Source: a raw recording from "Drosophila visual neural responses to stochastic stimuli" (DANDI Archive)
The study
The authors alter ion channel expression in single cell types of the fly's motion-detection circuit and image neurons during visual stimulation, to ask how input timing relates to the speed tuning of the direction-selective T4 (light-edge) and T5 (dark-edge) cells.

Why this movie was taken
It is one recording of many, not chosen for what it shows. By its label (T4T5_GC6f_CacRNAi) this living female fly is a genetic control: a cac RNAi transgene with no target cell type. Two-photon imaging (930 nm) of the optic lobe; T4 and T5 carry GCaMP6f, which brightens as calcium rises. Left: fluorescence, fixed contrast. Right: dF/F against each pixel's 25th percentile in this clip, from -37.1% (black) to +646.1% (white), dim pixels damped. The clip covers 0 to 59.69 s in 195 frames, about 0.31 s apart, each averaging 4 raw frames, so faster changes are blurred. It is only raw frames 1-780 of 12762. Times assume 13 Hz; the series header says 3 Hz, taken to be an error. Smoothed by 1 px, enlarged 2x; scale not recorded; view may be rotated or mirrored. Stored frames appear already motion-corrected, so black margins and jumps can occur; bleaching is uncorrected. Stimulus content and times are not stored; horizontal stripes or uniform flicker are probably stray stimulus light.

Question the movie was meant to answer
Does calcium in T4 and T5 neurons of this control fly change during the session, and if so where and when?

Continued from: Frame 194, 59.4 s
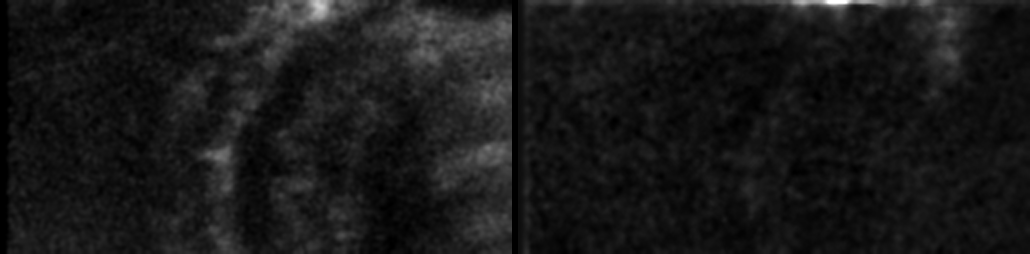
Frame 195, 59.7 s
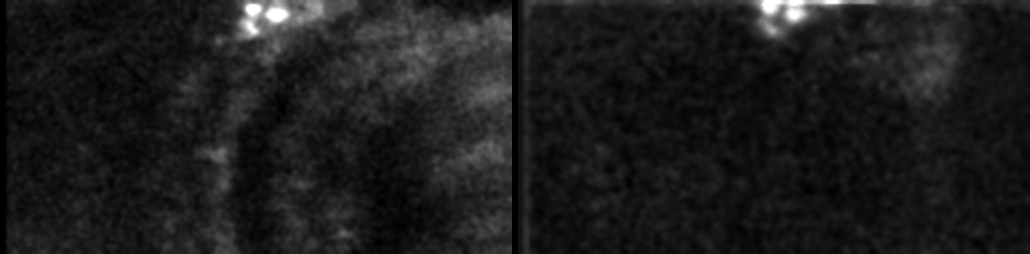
T4/T5 processes at the curved end of the bands now fire strongly, so the rise at 59.4 s was the start of a new burst. Within one frame, three compact foci become intensely bright on the outer side of the main band, where only faint strands lay before, while the earlier edge focus dims. The foci are saturated in fluorescence itself and extend inward from the unreliable margin. They also occupy the same places, in the same arrangement, as the foci at 11.1 s, so abrupt calcium entry into the same few terminals or dendrites fits far better than an edge error or chance tissue movement.

The patch across the gap broadens and weakens without resolving into processes, so out-of-focus activity or movement remains possible there.

The 11 and 23 s bursts also began at the curved end, whereas those at 34 and 46 s ended there. The return after 48.6 s of the first burst's opening pattern, again over a rising stray glow, suggests a repeating stimulus sequence that has come back to its first light edge, although the clip stops before any sweep can be followed.

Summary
T4 and T5 cells compare input timing from neighbouring points in visual space, so light or dark edges moving in a preferred direction depolarise them and admit calcium, which GCaMP6f reports with a lag. In this no-driver control, processes sat mostly at low calcium between events. Local transients came first (3-7 s). Four bursts followed at about 11-13, 23-26, 34-36 and 46-49 s, each crossing the visible layers in roughly 2 to 2.5 s. The first two travelled away from the curved end, the last two toward it. The outermost band responded mainly to the first pair and the main band mainly to the second, while the region across the dark gap followed all four. An outermost-band patch also fired at 32.3 s. A glow filling even the unlabelled gaps rose around the first and third bursts and fell around the second and fourth; it is probably stray display light, suggesting light edges, then dark edges. After near-silence from 52 to 57 s, the pattern of 11.1 s reappeared at 59.7 s. Two other recordings of this genotype sweep the same ways at nearly the same times, so the sweeps are very probably stimulus-driven rather than spontaneous waves.

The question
Yes for this minute, not for the session. Calcium changes clearly: the population is near reference at 0.0 and 30.5 s, clusters on both sides of the gap fire in order during four sweeps, the main-band pair is active from 37.2 to 39.7 s, and foci reappear at the curved end by 59.7 s. Weak, field-wide rises between about 10-25 and 34-50 s are partly stray light, not calcium, and brain shifts make other faint changes uncertain. The clip covers about 6% of the recording, so changes over the whole session are unknown. Stimulus direction and edge type are inferred, not recorded, T4 and T5 share one label, and speed tuning cannot be read.

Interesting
1. Neighbouring bands prefer opposite sweep directions: mean peak dF/F along the outermost band is about 190-210% for sweeps away from the curved end and 70-110% toward it, and along the main band about 80-90% and 230-250%. In other work, adjacent lobula plate layers represent opposite motion (PMC7069908), layers 3 and 4 being upward and downward (PMC5582866). I am confident of the selectivity, less so of which layers these are. Subtype-specific drivers would settle it.

2. Across the gap, the lower deeper parallel strands fire mainly as the glow falls (about 470-530% at 25.2 and 46.5 s, against 110-150% in the other two bursts), though they also rise locally at 41-45 s while the display seems bright. A neighbouring spot responds best in the two bursts with rising glow. They could be T5 and T4 processes respectively. My confidence is moderate; T4-only or T5-only labelling with logged edges would test it.

3. The main-band pair and deeper strands fire again near 41.0, 42.8 and 44.9 s, when the brain also shifts about every two seconds and the two other control recordings show no clear counterpart. Behaviour-linked activity or movement through focus could explain this; my confidence is low. Tracking the fly's movements and a calcium-insensitive marker would separate them.

